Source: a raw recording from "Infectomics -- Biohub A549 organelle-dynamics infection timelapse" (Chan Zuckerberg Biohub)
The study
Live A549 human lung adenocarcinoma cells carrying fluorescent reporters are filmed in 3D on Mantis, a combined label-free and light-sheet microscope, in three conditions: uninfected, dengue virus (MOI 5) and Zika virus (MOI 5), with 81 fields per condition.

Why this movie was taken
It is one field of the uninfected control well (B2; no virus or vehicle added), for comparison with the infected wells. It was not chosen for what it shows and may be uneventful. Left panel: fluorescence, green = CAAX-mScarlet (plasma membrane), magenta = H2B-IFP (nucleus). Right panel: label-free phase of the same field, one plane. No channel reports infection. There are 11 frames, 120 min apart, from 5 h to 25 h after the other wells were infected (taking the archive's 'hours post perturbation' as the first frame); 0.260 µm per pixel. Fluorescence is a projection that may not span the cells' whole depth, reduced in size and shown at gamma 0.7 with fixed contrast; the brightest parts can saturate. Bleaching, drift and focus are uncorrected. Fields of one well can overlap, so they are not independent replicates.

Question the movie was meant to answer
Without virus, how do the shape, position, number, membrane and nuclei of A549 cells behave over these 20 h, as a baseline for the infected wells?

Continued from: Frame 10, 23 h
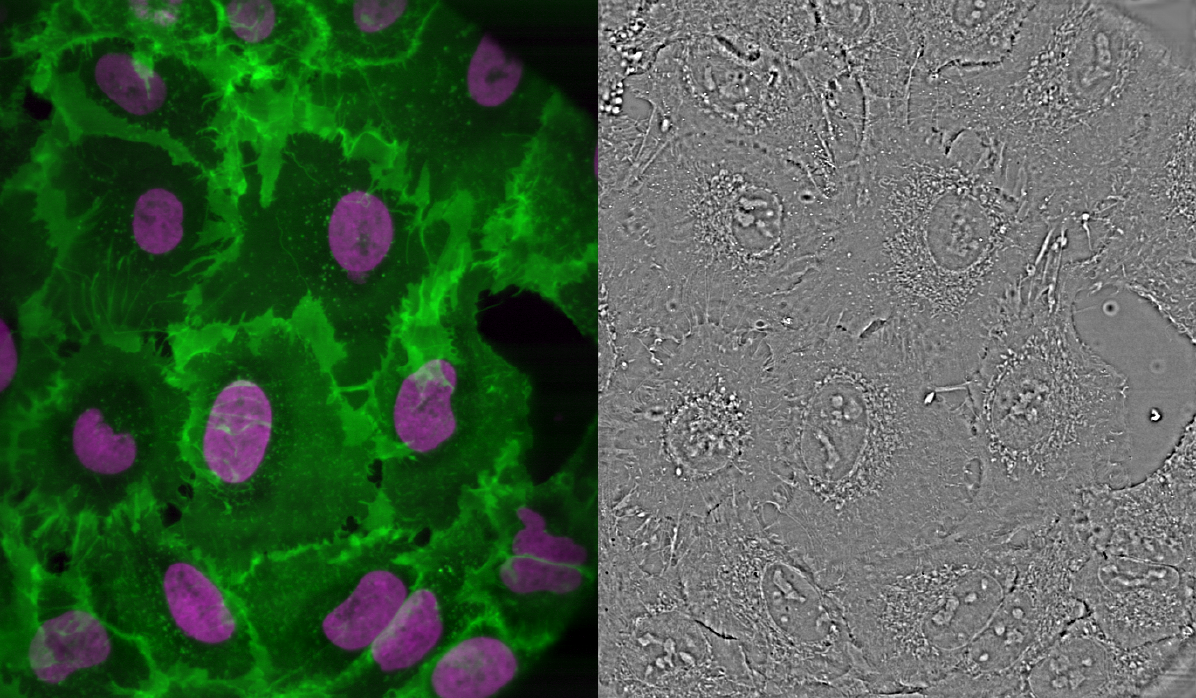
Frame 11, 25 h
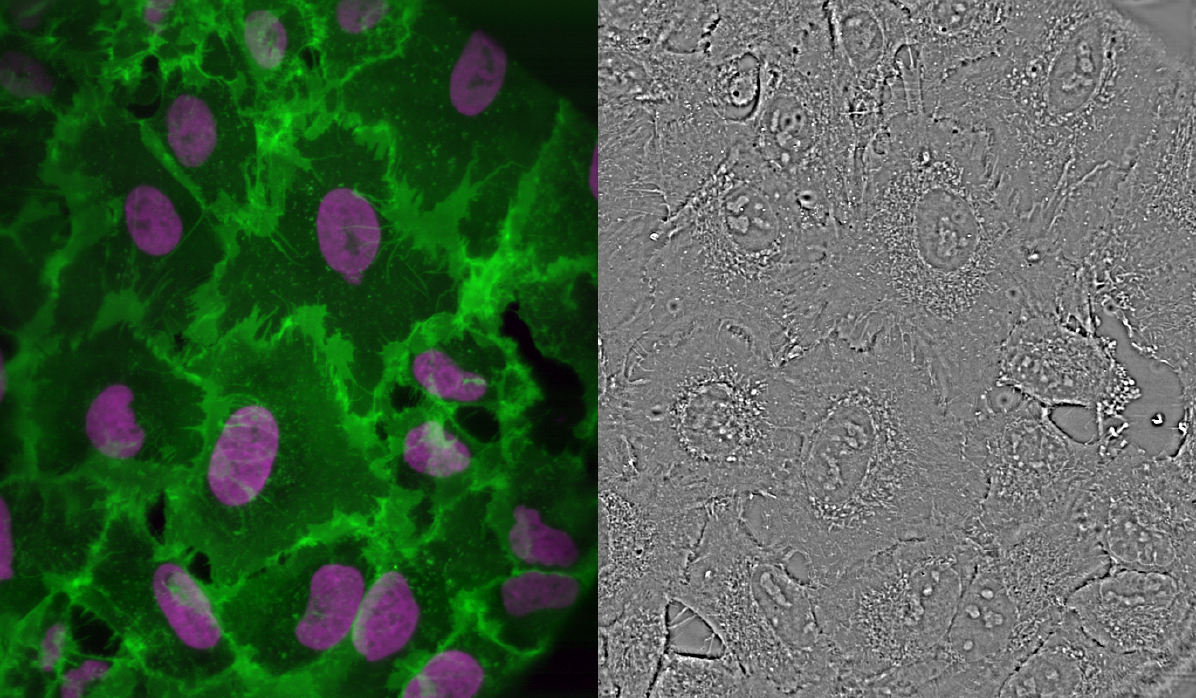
The lobed-nucleus cell has very probably divided, the fourth division and again missed between samples. Its single nucleus is replaced by two smaller, bent ones in compact, thick-edged cells, with new openings between and beside them where the mother's lamella had covered the substrate. CAAX-rich membrane overlies both nuclei, as in earlier daughters. Attachment and rapid respreading argue against death, and the bare area beyond has narrowed as surrounding cells advance.

A fifth division is probable in the lower sheet: one large nucleus has given way to two small, bent H2B masses beside a newly opened gap, crossed by taut strands like the fibres left by earlier divisions. One mass lies close to the field edge, so this case is less certain. The far-side pair now has two separate nuclei with a phase border between them, strengthening that case.

A broader CAAX-rich patch lies along the sheet-edge cell's flank, probably overlapping lamellae, though which cell owns it is unclear. Its H2B body is now fan-shaped, brighter and continuous with the nuclear pole, like a nuclear bud. Without virus, then, rounding, transient gaps and irregular nuclei are ordinary here; the recurring pattern is division followed by respreading and repair, with no clear death.

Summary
A549 cells form a loose sheet in which protrusion, adhesion and tension constantly rearrange contacts, and division repeatedly disrupts local cover. At 5 h one cell is rounded on retraction fibres; by 7 h two respreading daughters have replaced it. From 9 to 11 h a probable daughter crawls onto bare substrate, and neighbours from both sides meet across the gap. From 13 to 15 h lamellae close some holes while probable tension opens others. A large cell in the upper sheet has very probably divided by 17 h, leaving a gap that its daughters and neighbours shrink by 21 h and close by 23 h. The far-side cell has probably divided by 21 h, and the lobed-nucleus cell very probably by 25 h, when new small openings surround its daughters. A fifth division, in the lower sheet, is probable by 25 h. Bare substrate falls from about 36% of the phase field at 5 h to about 3% at 23 h, through spreading, division and entry of cells from outside. Chromosome segregation itself always fell between samples.

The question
The movie answers it partly. Shape and position change continually: ruffling fronts reverse, contacts are exchanged, and a loose sheet (5 h) becomes nearly continuous (23 h), with fresh openings at 25 h. Membrane signal persists at ruffles, contacts and patches beside or over nuclei. Nuclei range from smooth ovals to notched forms (11, 15 and 21 h). One sheet-edge nucleus loses its notch by 15 h, and its H2B area rises from about 94 to 317 µm² over the 20 h, against 270 to 378 µm² in the smooth-oval nucleus; growth and flattening, or entry into the imaged depth, could explain this. Visible nuclei rise from 12 to about 24, including those cut by the edge, but cells cross the field edge, so this is not a growth rate. Five probable divisions are supported by before-and-after pairs at 5/7, 15/17, 19/21 and, twice, 23/25 h; the last, near the field edge, is the least certain. Another uninfected field of this well shows condensed chromosomes in a cell ringed by the same radial fibres at 13 h and two nuclei there at 15 h, which supports the mitotic reading of the rounded cell. No clear death appears. One field with two-hour sampling cannot give baseline rates or establish differences from infected wells.

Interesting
1. Newborn nuclei are often bent beside or beneath CAAX-rich membrane, and one probable daughter became a regular oval by 21 h. Reassembling Golgi or recycling membrane may indent early-G1 nuclei; overlying lamella is an alternative. The association is suggestive, but some interphase nuclei are also notched or overlain by CAAX signal, and the cause is not shown. Golgi and lamin markers, faster 3D imaging and Golgi disruption would test it.

2. One sheet-edge cell carries a small, dim H2B body from at least 7 h, first in the nuclear notch, from 15 h at the nuclear pole, and resembling a nuclear bud at 25 h. Its persistence over 18 h is convincing. A dip in H2B signal separates it from the nucleus at 9 and 17 h, which favours a micronucleus that sometimes touches the nucleus, but its signal stays below that of the nucleus, as in blebs; in mouse fibroblasts, blebs are consistently less DNA-dense than the nucleus while micronuclei vary (PMC11883270). Limited imaging depth leaves this unresolved. Lamin B1, a nuclear-import reporter and cGAS staining could distinguish intact from ruptured envelopes, which matters when infected wells are scored.

3. Neighbours advance as mitotic gaps open, and CAAX-rich flaps then form at contacts. Rounding may release contact inhibition, followed by temporary lamellar overlap. Confidence is moderate for the advance, lower for overlap. Mosaic membrane labels, frequent z-stacks and Rac or Arp2/3 inhibition would test this.

